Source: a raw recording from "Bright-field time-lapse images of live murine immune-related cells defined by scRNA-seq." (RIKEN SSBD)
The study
The depositors filmed single live mouse cells, then isolated each with an automated cell picker and profiled it by single-cell RNA sequencing, which gave its type. One set covers three cell lines (T cell, leukemia, hematopoietic progenitor); the other covers primary peripheral blood mononuclear cells (CD4+ T, CD8+ T and B cells).

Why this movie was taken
It is one of many in the blood-cell set, pairing a cell's live images with its sequencing-defined type; it was not chosen for any event. The cell is a primary CD8+ T cell. No treatment, stimulus or control is recorded; medium, temperature and substrate are unknown. Imaging is greyscale bright field, one focal plane, 20x objective (Nikon Ti2-E). There is no reporter: brightness is optical contrast and depends on focus. There are 30 frames, 1 min apart, 0 to 29 min. The field is a 32 x 32 µm crop, enlarged 4x (0.08 µm per pixel as shown; originally 0.32 µm), with fixed contrast and no frames dropped or averaged. The crop appears re-centred on the cell each frame (inferred), so travel across the dish cannot be read. Any other cell in view is of unknown type.

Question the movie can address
What do the cell's outline, size and internal texture look like over 29 min, and do they change?

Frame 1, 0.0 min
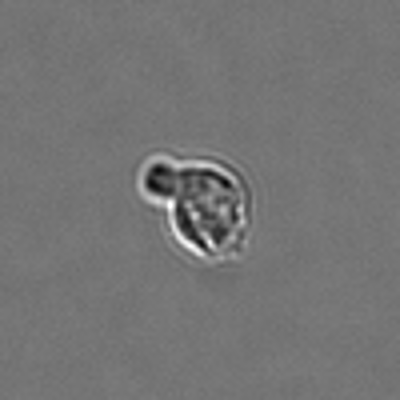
This is a single mouse CD8+ T cell, a blood lymphocyte that, once primed, kills infected or tumour cells. Most of a resting T cell's volume is nucleus, with a thin rim of cytoplasm holding mitochondria and a few vesicles. Beneath the membrane, a cortex of actin and myosin sets the shape. When T cells polarise, actin polymerisation typically pushes out a thin front while myosin contraction gathers a knob-like uropod at the rear; where the cortex weakens or detaches, pressure inflates a bleb instead. With no stimulus recorded, the movie probes this baseline behaviour: whether outline, size and texture hold or remodel over 29 min.

The cell is already asymmetric rather than a resting sphere. Its body is about 6 by 7.5 µm, normal for a small lymphocyte, and carries a smooth, rounded knob roughly 2.5 µm wide joined by a broad neck. The opposite margin is thin, uneven and beaded, which would fit a ruffling front with the knob as uropod. One frame cannot establish that: the knob could also be a bleb or an adhering platelet or cell fragment. The grainy interior probably reflects organelles and nuclear texture, though focus shapes it too. The sharply bounded edge gives no sign of lysis, but early apoptotic blebbing remains possible.

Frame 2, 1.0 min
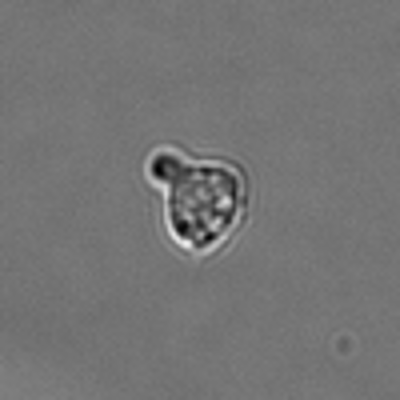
The T cell is on the move: it shifts about 10 µm against the fixed background in this minute, away from its knob, so the knob trails and the thin, beaded margin lies on the leading side. That speed suits amoeboid crawling, although flow could also carry a loosely held cell. Meanwhile the ragged fringe has given way to a nearly continuous edge, and the body tapers to a blunt point, leaving only a faint irregularity on its flank. Actin-rich ruffles in T cells can disassemble and be pulled in on this timescale, so front turnover is a plausible cause. Tilt or a focus shift could also hide a thin fringe.

The knob remains attached, at most slightly smaller. Its trailing position suits a uropod, but a slow bleb or a dragged platelet or fragment is not excluded. The interior has become more evenly speckled, perhaps as organelles or the nucleus shifted, though refocusing could do the same. The edge stays intact and the body shows no swelling or new blebs, so nothing yet points to death.

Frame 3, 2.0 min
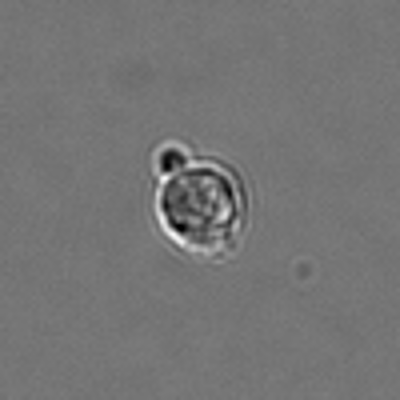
The T cell has rounded its body and again carries a thin, ragged margin on the side away from the knob, so the loss at 1.0 min was temporary rather than a lasting withdrawal. Repeated extension and retraction would suit an actin-driven front, where ruffles assemble and collapse within a minute, although tilt or refocusing could also hide and reveal the fringe. The blunt taper has gone with little change in body size, which favours cortical reshaping or rotation over swelling.

The knob persists but its neck is more pinched, with a bright boundary now nearly separating it from the body. Myosin could be narrowing the base of a uropod, but an attached platelet or fragment would look similar. The cell has moved about 7 µm further, fringe-first and knob-last. A nearby dark speck keeps its place in the background while the cell approaches it, so the speck is not drifting on its own. Fringe-first crawling fits, with passive carriage of the cell still possible.

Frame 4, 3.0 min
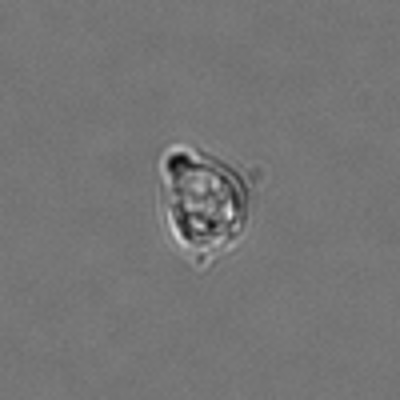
The T cell has drawn itself out along the axis from the knob to the ragged side. Its body is slightly narrower, and the knob has broadened back into it, so the pinched neck at 2.0 min was transient. A neck that opens and closes like this suits a uropod or bleb continuous with the cytoplasm and weakens the case for an attached platelet or fragment, although tilt could make two separate objects overlap.

On the leading side, the diffuse fringe has given way to a single small point about 1 to 2 µm long. Local actin polymerisation could push this out. A shrinking remnant of the fringe would look similar, whereas a strand stretched from an adhesion would be expected to trail.

The cell has moved another 8 to 9 µm in the same direction, knob-last, and has come alongside the fixed speck. Three minutes of travel with the same end behind fits crawling with a uropod, although a cell carried by flow could also trail a knob. The interior looks coarser, perhaps from shifting organelles or focus, and the edge remains intact.

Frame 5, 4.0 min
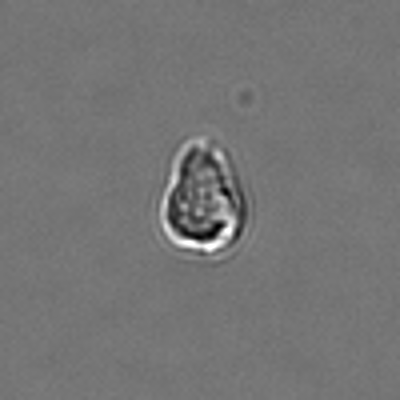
The T cell has absorbed its knob into a tapered trailing end, becoming a pear about 9 µm long and 6 µm wide. The narrow end now runs smoothly into the body, with no neck. This further weakens the idea of an attached platelet or fragment, and suits a uropod being remodelled as myosin pulls its contents forward. In T cells crawling through matrix, uropod retraction with front widening is one phase of a cycle of roughly 100 s [PMC9090490]. A retracting bleb, or rotation hiding the knob, could look similar here.

The small point has shrunk to a slight nub on a broad, rounded leading end, so it was short-lived. That end has a thicker dark band and brighter rim, perhaps from rounding up, though a focus change could produce this.

The cell has advanced about 6 µm, broad end first, its shortest step so far, leaving the fixed speck behind the narrow end. Travel therefore continues without a distinct knob. Overall size is similar and the edge remains intact.

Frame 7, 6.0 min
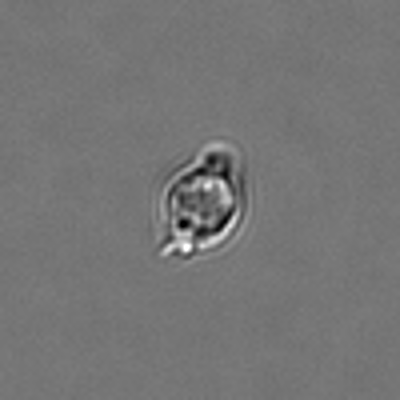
The T cell has re-formed its knob at the same trailing end, so the absorption at 4.0 min was a temporary reshaping. By 5.0 min a neck had returned behind the narrow end, and by 6.0 min a rounded lobe about 2.5 to 3 µm wide sits on a rounder body. Return to one pole suggests lasting polarity, probably a uropod whose neck myosin repeatedly tightens and relaxes. Repeated blebbing at a weak patch of cortex, or tilt, remains possible.

The leading end became ragged by 5.0 min, then sent out a thin spike about 2 µm long by 6.0 min. Because the cell is moving toward that side at 9 to 10 µm/min, an actin-driven protrusion is likelier than a strand stretched from an adhesion left behind. The spike lies toward the other flank from the earlier ragged patch, while the knob has tilted the opposite way. The line of travel bent about 15° in the matching sense, so the polarised cell has probably turned.

A paler, rounded central region, possibly the nucleus, now stands out from the knob, though focus affects this. The body stays sharply bounded and has not swollen.

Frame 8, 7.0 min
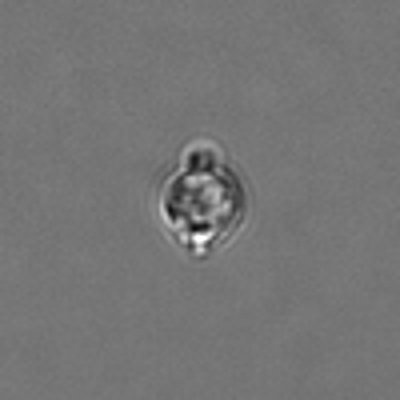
The T cell has pulled in most of its leading spike while keeping its two-ended shape. The roughly 2 µm strand is now a blunt stub about 1 µm long on a tapered end. The cell moved about 8 µm in this minute, spike end first, so loss suits an actin protrusion collapsing or being overtaken by the advancing body. Tilt could also foreshorten it.

The knob and the base of the former spike have both swung about 20° in the same direction, so they again lie on one axis. The cell has probably turned as a unit, and its polarity axis need not have been rebuilt. The knob's neck is now indented on both flanks, perhaps because myosin tightened it, although turning could simply expose the second side.

The body looks slightly broader, with a faint second contour along one flank. This could be a thin cytoplasmic margin spreading there, but focus or tilt could produce it, so it is weak evidence of swelling. The outline remains intact.

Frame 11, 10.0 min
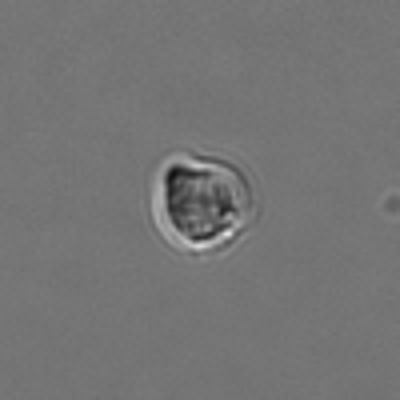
The T cell has pulled its knob back into the body over three minutes while spreading a thin margin along one flank. The knob shrank to a low cap at 8.0 min, a small nub at 9.0 min and a blunt corner at 10.0 min. This stepwise loss suits a uropod being emptied forward or a bleb retracting as its cortex contracts, and makes an attached platelet unlikely, though tilt could hide part of it.

The cell is now shorter and broader, about 7.5 µm each way, so the change looks more like redistribution than swelling. A smooth crescent 1 to 1.5 µm wide, poor in granules, covers the flank where a second contour was faint at 7.0 min and clearer by 9.0 min, strengthening the case for a spreading margin. It is probably an actin-filled lamella or a broad bleb.

The corner and the stub's bright remnant remain roughly opposite but have swung about 30 to 40°. The line of travel bent about 20° the same way in the last minute, so the corner still trails and the cell has probably turned. It covered 9 to 11 µm each minute, so losing the knob did not slow it. The interior's darker, finer texture may only reflect focus.

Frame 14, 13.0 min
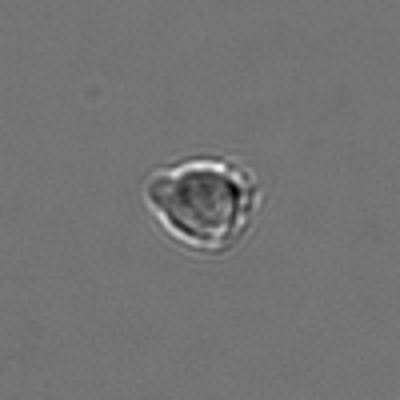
The T cell has rebuilt its knob and restored a ragged margin opposite, recovering the two-ended shape of the first frame. A nub reappeared at 11.0 min, became a rounded lobe about 2.5 µm wide with a bright boundary at its base by 12.0 min, then broadened into the body by 13.0 min. This second loss and regrowth suits a uropod repeatedly emptied and refilled as myosin tension shifts, but a cycling bleb would look similar.

The nub returned roughly 50° from the corner left at 10.0 min, as the line of travel bent nearly 30° the same way, so the rear probably swung round behind a turning cell. The knob then swung about 80° the other way by 13.0 min, with the fringe still opposite, while travel went straight on at 11 to 12 µm/min. For this moment the two-ended axis lay across the path. The body may have spun without steering, or been partly carried, although rapid repolarisation is possible.

The smooth flank crescent has given way to this beaded fringe, probably ruffling actin. Main body size is little changed and the outline remains intact, which argues against progressive swelling.

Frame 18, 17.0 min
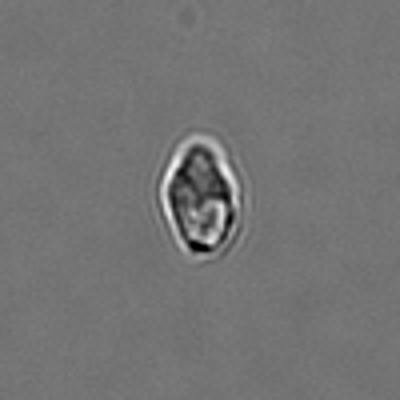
The T cell has turned its two-ended axis back in line with its travel and then stretched along it. The knob swung about 50° by 14.0 min and another 25° or so by 15.0 min, returning to the trailing side as the ragged margin settled at the front. They moved together, which supports rotation or a turn of one polarised cell over independent rebuilding of each end. The cell covered 9 to 13 µm each minute throughout.

The knob was already only a low cap at 14.0 to 16.0 min. In the last minute it merged into a tapered end as the body lengthened to roughly 9 to 10 by 6 µm, close to the pear at 4.0 min. Narrowing with lengthening suits cortical contraction squeezing contents along the axis rather than swelling, though tilt could contribute.

The fringe shrank by 16.0 min and is now gone, so that front has probably retracted or flattened. Internal contrast has sharpened since 15.0 min, with curved boundaries and a very dark spot at the former fringe end. The nucleus or organelles may have been deformed or shifted, but focus could produce this. The intact outline gives no clear sign of death.

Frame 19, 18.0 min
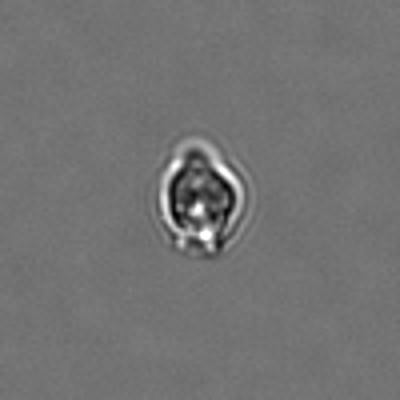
The T cell has shortened back into its two-ended form, re-forming the knob at the tapered end and a ragged margin at the opposite end. The axis hardly turned, so both ends returned where they had been lost, which supports a lasting polarity behind the changing outline. Myosin tightening a ring of cortex could recreate the neck of a uropod, while new actin ruffles build the front, but a recurring bleb at the knob remains possible.

The fringe is about 3.5 µm wide and 1 to 1.5 µm deep, with two bright points, and its loss at 17.0 min was therefore brief, or partly a focus effect. The main body is shorter and slightly wider, suggesting redistribution rather than net swelling.

The curved internal boundaries and very dark spot have gone, replaced by two bright spots near the fringe. These may be vesicles or folded membrane, but such a fast contrast reversal could be focus, which weakens the idea of a deformed nucleus.

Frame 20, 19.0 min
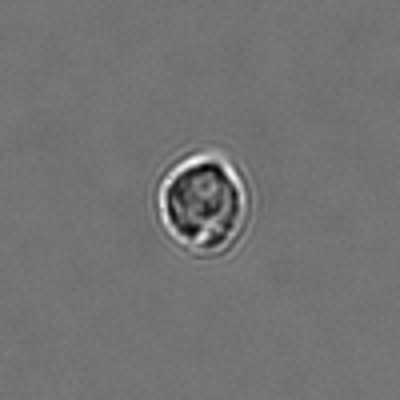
The T cell has pulled in both ends within a minute and become compact, with its body going from roughly 8.5 by 5.5 µm to 7 by 6 µm. Shortening with slight widening fits cortical tension drawing knob and fringe back into the body while ruffling actin disassembles. The cell could instead have tipped its long axis toward the viewer, hiding both ends at once. It still travelled about 11 µm in this minute, so propulsion or passive carriage continued without a visible front or knob.

Only a blunt corner remains near the knob's site, shifted about 20° but still on the trailing side, much like the corner left at 10.0 min. At 17.0 min the ends vanished as the cell stretched; now they vanish as it rounds, so losing them does not depend on elongation.

Where the fringe was, the margin is smooth and closed, with a bright slanting band setting off a small dark cap. This may be folded membrane or a fringe collapsed into a lobe. A faint ring near the corner could be a vesicle or nuclear structure, or focus. The outline shows no swelling or rupture.

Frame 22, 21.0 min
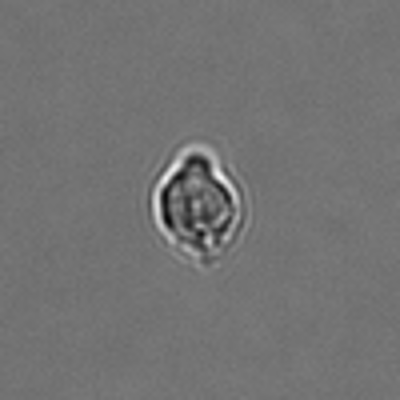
The T cell has rebuilt both ends after its compact phase, going from about 7 to 8.5 to 9 µm long. The end opposite the knob changed first. At 20.0 min the cell was still compact, but the dark edge there had opened into a pale patch with a bright spot, and by 21.0 min the margin was ragged with a fine point about 1 µm long. Ruffling actin probably restarted there before the knob, roughly 2.5 µm wide, rose from the remaining corner within the last minute.

The knob's return near that corner, with the earlier 20° shift largely undone, again suggests a lasting polarity, with cortical tension refilling a uropod; a bleb recurring at a weak site still fits. Width barely fell as length grew, so the cell may also have tipped back into the image plane, and a faint contour outside the corner at 20.0 min could have been an out-of-plane knob. The ring seen at 19.0 min did not persist, so it was probably focus or a transient arrangement. The body remains intact.

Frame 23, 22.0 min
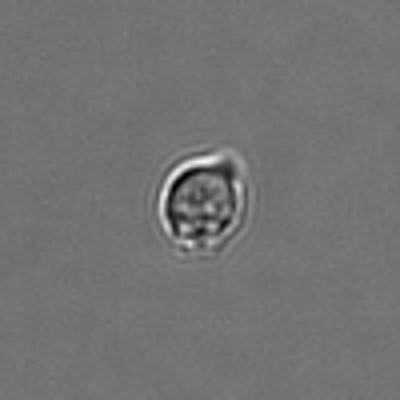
The T cell has shortened again as its path bends, and this time its two ends have moved out of step. The knob has shrunk to a blunt, hooked corner about 45° around the margin, while the ragged end has shifted only about 15° in the same direction, so the ends are no longer opposite. The line of travel turned by about 20 to 25° in the same sense, which keeps the corner on the trailing side. The cell has probably steered, with its rear swinging further than its front; flowing or unevenly contracting cortex could drag an emptying uropod sideways in this way. A bleb collapsing beside a new one, or tilt distorting the angle, remains possible.

The fine point has been replaced by a beaded fringe about 3 µm wide, so actin ruffles have probably spread along this margin, although the point could have collapsed into them. A rounded, paler region, perhaps the nucleus, now fills the knob side, with paired bright spots between it and the fringe. These may be vesicles or folds, or focus. The body has rounded without clear swelling, and its edge remains intact.

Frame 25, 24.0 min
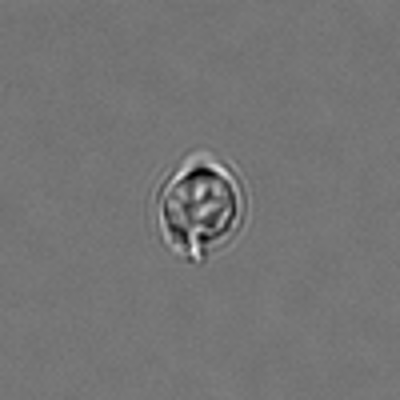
The T cell has rounded up and then extended both ends again. By 23.0 min it was compact, with only a blunt corner at the knob end and a slight irregularity on the opposite flank. The irregularity had shifted roughly 35 to 50° around the margin while the corner moved less, which put the ends roughly opposite again. The misalignment at 22.0 min was therefore brief, and probably reflected the front catching up with a swung rear rather than lost polarity.

By 24.0 min the corner has become a low, pale cap about 2.5 to 3 µm wide, and the opposite end has a bright rod projecting about 1.5 µm beside a smooth lobe. Both ends have swung the same way, the knob by about 25° and the protruding site by about 50°, lining the axis up with travel, which had straightened. The cell has probably turned while its front also shifted along the margin. Cortical tension may be refilling a uropod as actin extends the front, though a shallow bleb would also fit the cap. The rod seems to continue inward, so it may be a membrane fold or cleft beside the lobe rather than a free spike. Coarser, curved internal contrast could be reshaped nucleus or organelles, or focus. The body has not swollen.

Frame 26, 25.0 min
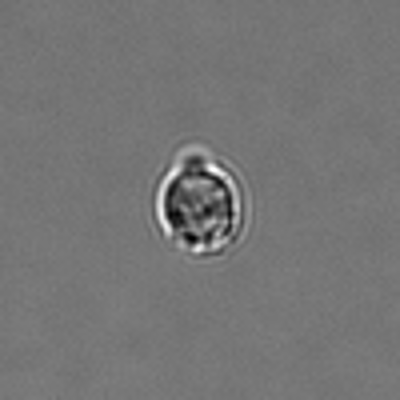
The T cell makes its longest step so far, about 16 µm in one minute, with its knob trailing in line. The low cap has filled into a true knob, while the leading end has traded the rod and smooth lobe for a short beaded margin. The knob is about 2.5 to 3 µm wide and now stands roughly 1.5 µm proud. A dark core lies at its base, where the body's dark edge is less continuous than before, so cytoplasm has probably flowed through an open neck. Myosin tension refilling a uropod would do this, and so would a clear bleb inflating and then taking in contents.

At the leading end, the rod and its inward cleft vanished within a minute, leaving a row of bright spots about 3 µm wide. A membrane fold probably relaxed or was pulled in as actin ruffles reorganised, rather than a lasting spike being lost.

The axis hardly turned, and overall length stays near 8.5 to 9 µm, so the ends remodelled in place without swelling. The surge could be fast crawling or a passing push from flow. The brighter rim and finer interior may be refocusing.

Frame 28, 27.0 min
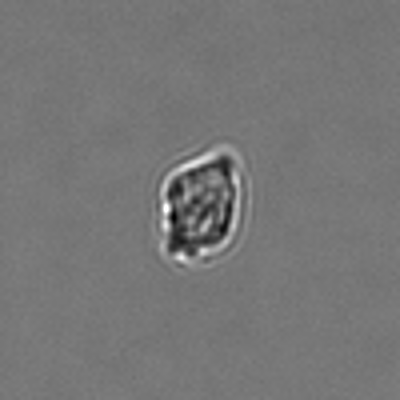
The T cell has thrown out and then mostly withdrawn its clearest front so far, on the side toward which it travels. At 26.0 min a thin, folded lobe about 3.5 µm wide and 2.5 to 3 µm deep extended opposite the knob, stretching the cell to 10 to 10.5 µm. Its faint contrast and creases suit an actin-rich sheet that excludes nucleus and granules, and argue against a simple bleb, which is usually smooth and round. The body tapered into the trailing knob at the same time, as expected if uropod contraction and front extension are coupled. The cell advanced only 8 to 9 µm in each of these minutes, so throwing out the sheet brought no extra speed.

By 27.0 min the lobe had collapsed to a ragged corner, with fresh beading along the adjoining flank, and the knob had merged into an angular point. Ruffling has probably spread there as the sheet folded back. Both ends swung about 30° the same way while travel held straight, favouring rotation of one polarised cell. The angular outline could reflect uneven cortical tension or local adhesion. The streaked interior may be focus; the edge remains intact.

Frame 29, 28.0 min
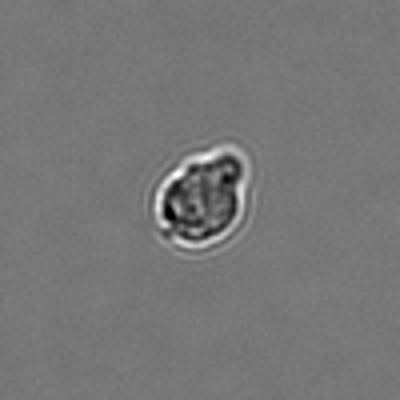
The T cell has shed its angular outline and rounded its body to about 6 to 6.5 µm, while a knob roughly 2.5 µm wide has re-formed from the point left at 27.0 min. Shallow indentations now mark the knob's neck on both flanks. Cortical tension has probably smoothed the corners while a myosin-rich ring reshaped a uropod, though an inflating bleb could look similar. The angles were therefore short-lived, which argues against firm, lasting adhesion there.

Opposite the knob, the ragged corner and adjoining beading have shrunk to a dark nub less than 1 µm across, set in a gap in the bright rim, so the ruffling front has nearly finished withdrawing. A very dark spot just inside, resembling the one at 17.0 min when the fringe had also gone, could be gathered membrane or cytoplasm, or a focus effect. Both ends have turned only about 15° together, so polarity outlasted the collapsed front. The rounded, clearer interior may be nucleus, and the body has not swollen.

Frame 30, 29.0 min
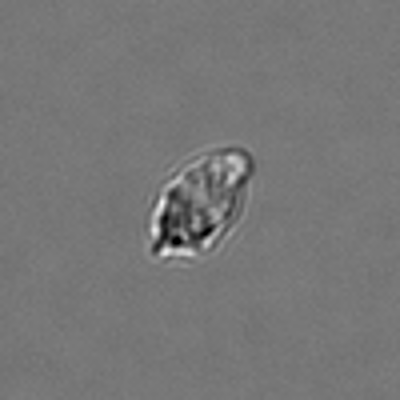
The T cell has stretched along an almost unchanged axis, going from about 9 to 10 to 10.5 µm long, plus a short spike, while narrowing to about 5.5 µm. The knob has merged into a smooth, tapered end, as at 4.0 and 17.0 min. Cortical contraction has probably squeezed contents along the axis. The knob end's rim is now dark and its interior bright, while the opposite rim stays bright, so the ends may lie at different heights; a tilting cell could explain part of the stretch.

The dark nub has become a spike about 1 µm long at one corner of a flat, slightly concave leading edge, so withdrawal of that front did not finish. Actin may hold out the corners. The very dark spot persists as the spike grows, weakening its link with front loss. The path has bent about 20° toward the body's axis, which the knob had already reached.

Over 29 min the cell crossed about 300 µm of the field at roughly 10 µm/min, almost always with the knob end behind, without progressive swelling or rupture. A live, polarised cell crawling with a uropod is the best reading, although flow or another passive push may have helped.

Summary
A T cell's shape depends on its actin-myosin cortex: actin polymerisation typically extends a thin front, while myosin contraction gathers a rear knob, the uropod. This CD8+ T cell travelled for 29 min around a recurring two-ended layout. Measured against the fixed background, it crossed about 300 µm on a nearly straight path, at about 10 µm/min (6 to 16), with the knob end behind. At 0.0 min it carried a knob about 2.5 µm wide opposite a ragged margin. The knob merged into a tapered end as the body elongated at 4.0, 17.0 and 29.0 min, and shrank to a corner as the body rounded at 10.0, 19.0 and 23.0 min. It re-formed after each loss except the last, which ended the movie. The leading margin changed within single minutes, forming a spike (6.0), beaded fringes (13.0, 18.0), a rod (24.0) and a folded sheet (26.0) that collapsed by 27.0. The knob usually swung as the path bent, but lay well off the line of travel at 13.0 min and out of line with the fringe at 22.0. Crawling with a uropod is the best reading; cortical contraction and actin turnover are probable causes. Cycling blebs, tilting and passive carriage remain alternatives.

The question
Outline clearly changes: knobbed at 0.0 and 6.0 min, pear-shaped at 4.0, stretched at 17.0, round with a low cap at 24.0 and elongated at 29.0. Projected length ranges from about 7 to 10.5 µm, but lengthening often accompanies narrowing and reverses, so there is no progressive swelling or shrinkage. Volume is unmeasured, because one focal plane cannot separate stretching from tilting. Internal texture shifts between grainy, curved and streaked, but focus can do the same, so real movement of nucleus or organelles is unresolved. The edge stays intact, giving no sign of lysis. T cells crawling through matrix can cycle their shape in about 100 s [PMC9090490], so one frame a minute is too sparse to time such a cycle. The movie shows travel, but not what drives it.

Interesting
First, the cell moves fast and straight with no recorded stimulus. Its speed matches T cells in lymph nodes [PMC4865483] and exceeds the 5 to 6 µm/min mean of activated human T cells on ICAM-1 [PMC3428288]. The trailing knob also fits the usual size of a uropod, up to about 3 µm wide [PMC2276041]. Another CD8+ cell in the set is round while still and trails a knob while moving, and a B cell barely moves, which favours crawling over a steady stage shift. However, several cells on different plates head the same way, and this one does not slow when compact, so flow or a shared gradient may contribute. Confidence is high for the travel and trailing knob, moderate for active crawling. Tracking beads beside the cells, and blocking actin, would test it; the paired transcriptome could reveal an effector or memory state.

Second, the knob disappears both during elongation and during rounding. Whole-cell squeezing and local retraction may be separate processes. Confidence is moderate for the shapes and low for the mechanisms. Fast 3D membrane imaging, with and without myosin or ROCK inhibition, would separate them from tilt.

Third, a very dark spot recurs opposite the knob at 6.0, 17.0, 28.0 and 29.0 min. It could be gathered membrane, an organelle or dense chromatin, or just focus; confidence is low. Focal stacks with nuclear, mitochondrial and membrane dyes would identify it.

